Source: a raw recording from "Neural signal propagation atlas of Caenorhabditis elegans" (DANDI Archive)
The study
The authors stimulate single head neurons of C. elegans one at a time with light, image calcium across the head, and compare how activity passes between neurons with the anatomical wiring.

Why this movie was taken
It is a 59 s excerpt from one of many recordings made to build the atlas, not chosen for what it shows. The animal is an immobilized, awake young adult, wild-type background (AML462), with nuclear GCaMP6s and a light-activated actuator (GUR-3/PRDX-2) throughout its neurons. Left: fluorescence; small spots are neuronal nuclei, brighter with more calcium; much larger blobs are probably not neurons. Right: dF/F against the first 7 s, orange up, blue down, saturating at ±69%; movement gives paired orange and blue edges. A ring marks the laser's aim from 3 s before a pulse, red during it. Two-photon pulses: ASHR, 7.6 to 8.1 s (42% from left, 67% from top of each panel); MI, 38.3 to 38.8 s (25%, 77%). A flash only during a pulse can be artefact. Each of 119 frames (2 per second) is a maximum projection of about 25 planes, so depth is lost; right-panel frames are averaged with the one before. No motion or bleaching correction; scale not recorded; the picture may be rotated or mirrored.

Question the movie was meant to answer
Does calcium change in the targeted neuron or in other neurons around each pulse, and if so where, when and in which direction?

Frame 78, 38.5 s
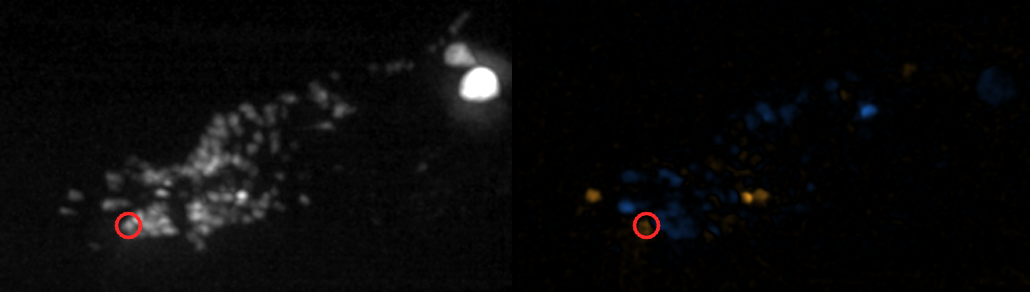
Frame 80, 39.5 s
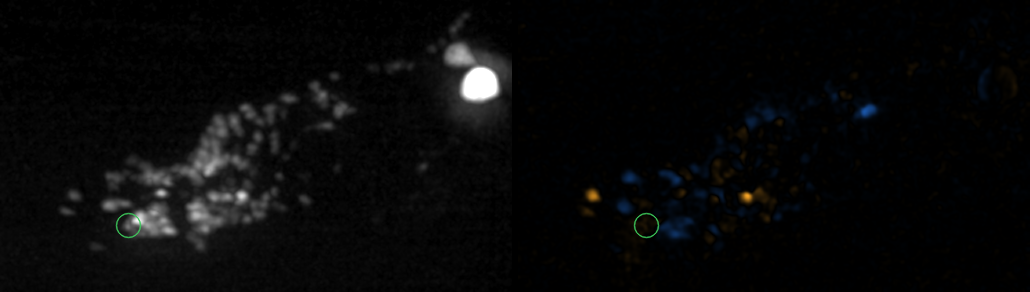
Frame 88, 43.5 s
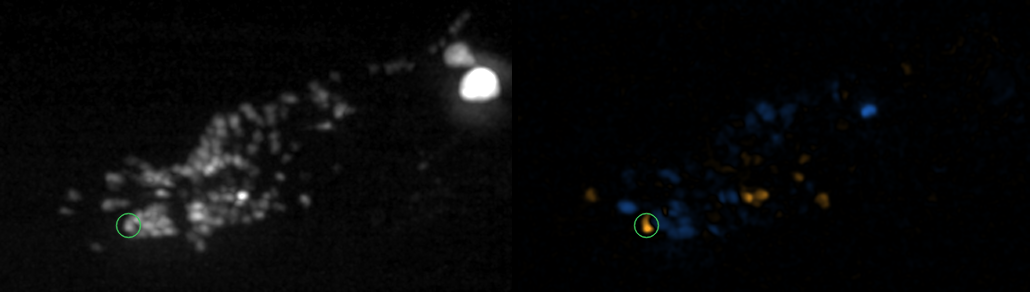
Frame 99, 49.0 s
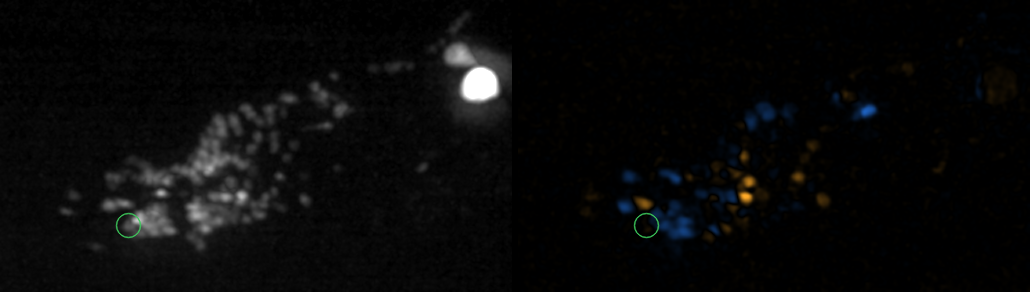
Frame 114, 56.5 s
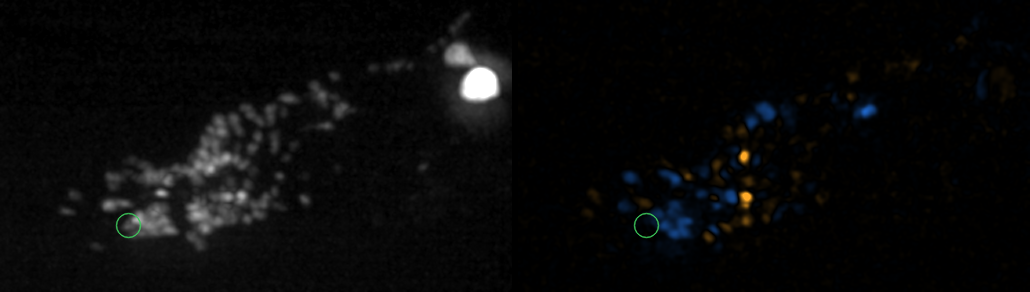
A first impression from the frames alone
Staggered rise in scattered rear nuclei after MI's pulse. Seen: one rear nucleus that had been flat for 40 s rises from 40.0 s, a second from about 42 s and two more from about 44 s. All are strongest near 46 to 47.5 s and decline slowly, while nuclei between them stay flat. Known: the pharyngeal network connects to the rest through the RIP pair, so fast wired spread from MI should be limited. Inference: extrasynaptic peptide signalling, an RIP route, or a spontaneous shared event are all possible. The first onset falls within about 0.5 s of MI's own nuclear rise, which is very early for slow diffusion.

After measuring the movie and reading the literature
Rear nuclei brighten after an enteric neuron's pulse
After the only pulse to the worm's throat neuron MI in this clip, four small nuclei, possibly at the back of the throat, brightened over about four seconds; whether the pulse caused this is untested.

What is not tested comes first: this is one MI pulse in one animal, with unnamed responders, so cause and route are open.

MI belongs to the worm's pharynx, a nearly self-contained enteric nervous system of twenty neurons. After its pulse at 38.3 s there was a one-frame laser flash, then MI's nuclear calcium climbed from 39.5-40 s, reached about +79% at 42-44 s and was gone by 50 s.

The reader's observation holds. Four small rear nuclei, near baseline before, reached +48 to +65% by 46-48 s and decayed slowly. They passed 3 SD at 40, 42, 43 and 44 s; first-before-last order survives 99.6% of resamples, but the middle pair cannot be ordered, and the first onset, fitted as a ramp, could precede the pulse. Excluding MI and two pixels of the drawn ring, they are 4 of 91 local maxima that gained over 30%, and 4 of 8 in the sparse rear region. Drift, centroids and widths barely changed. Maximum projection hides depth but would not produce four rises at fixed places, and the traces come from the unaveraged panel.

The interpretation needs correcting. The reader assumed the rear nuclei are outside the pharynx. They lie sparsely behind the ganglia, about where the terminal bulb should be if nuclei are 2 um wide. I infer, at about 60%, that most are pharyngeal; then there is no RIP bottleneck. M1 has its cell body in the terminal bulb, receives MI synapses, and contacts I5 and M5. MI also makes TRH-1, whose receptor is in M1, M2, M3 and I5. The movie cannot separate these routes.

Against causation: two of the four rose slightly after the ASHR pulse (+12%, +17%), and R2 and R4 co-varied before MI's pulse (r 0.61), though less once detrended (0.40). Three other nuclei rose and eight fell in the same interval. A chance event would start within 5 s of MI's pulse about one time in ten. For causation: in 49-57 earlier windows the largest joint rise was 3.8%, against 43% after MI. I put spread within the pharynx at 45% and coincidence at 40%.

None of five other movies has a known MI pulse. The nearest paper opened, PMC8331187, covers this circuit with light but not MI alone; the source paper may plot MI pairs in an averaged map I could not view. Decisive test: named traces of every MI trial against unstimulated recordings, then unc-31.

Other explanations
1) Spontaneous shared event coincident with the pulse, about 40%. For: one event; by my arithmetic one random event in this clip starts within 5 s after the MI pulse about 10% of the time; R2 and R4 co-vary before it (r 0.61, no circular shift as high; R2-R3 0.44, p 0.03; R3-R4 0.34, p 0.07); three other nuclei rise and eight fall in the same interval, so the network was changing. The R2-R4 correlation is partly a smoothing/slow-trend effect: detrended and unsmoothed it is 0.40, with R2-R3 -0.02 and R3-R4 -0.08. Against: R1 is not positively correlated with R3 or R4 (-0.39, 0.01); no joint rise in the earlier windows.
2) Somatic neurons reached through RIP or by peptide, about 10%. For: rear lateral neurons may lie at this level; peptides are predicted to cross pharynx and nerve ring. Against: no identity evidence, and few other nuclei rise.
3) Indirect effect of pharyngeal muscle contraction, about 3%. Against: no displacement or width change.
4) Stray laser light on the actuator, about 1%. Against: far from the aim, delayed, staggered.
5) Movement, focus or display artefact, about 1%.

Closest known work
Nearest opened: PMC8331187, Sando et al. 2021 (passages): M1 gets direct synaptic input from MI and others, M1 soma calcium rises with light, I2 and I4 contribute; M1 synapses on I5, M5, MI and others. Same circuit; differs in using light/ROS, not single-cell MI activation, with no MI-to-M1 test in the passages read.
PMC10632145 (opened, passages): same recordings and method, averaged pairwise map, M1-stimulation video; no account of this sequence in the passages read.
PMC8989417 (opened, passages): 20 interconnected pharyngeal neurons joined to the rest by RIP; MI glutamatergic and trh-1 positive; trhr-1 in M1, M2, M3, I5. No activity.
PMC7615469 (opened, passages): predicted peptide links between pharynx and somatic neurons. No MI recording.
PMC3815062 (opened, passages): M1 cell body in the terminal bulb.
PMC4791602 (opened, passages): pharyngeal nervous system and pumping; no MI result there.
Cook et al. 2020 pharyngeal connectome: cited in these, not opened.
Left as new: only this single-trial staggered rise of four unnamed nuclei after an MI pulse.

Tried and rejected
An ROI for MI that followed the brightest pixel jumped to a declining neighbour; replaced by a fixed ROI at (130,228) (a check versus 10). The first 77-spot detector missed MI, so it lacked a positive control; rerun with a finer one that finds MI. My earlier '4 of 5 rear spots', 'no response to ASHR' and 'neighbours within 3%' were too strong and are narrowed here to 4 of 8, small R2-R3 rises, and selected neighbours only. Movement and focus were rejected by drift, centroid and width. Projection: a maximum projection could let another cell at the same place in depth supply the light, and it rules out 3D identity; it would not by itself create four rises at fixed places. The traces use the unaveraged left panel, so right-panel two-frame averaging cannot create the stagger. The 59 s excerpt limits the spontaneous-rate estimate and is the main weakness. Rising-spot counts in other movies were confounded by movement in other6 and not used. Searches for MI stimulation found no direct match.

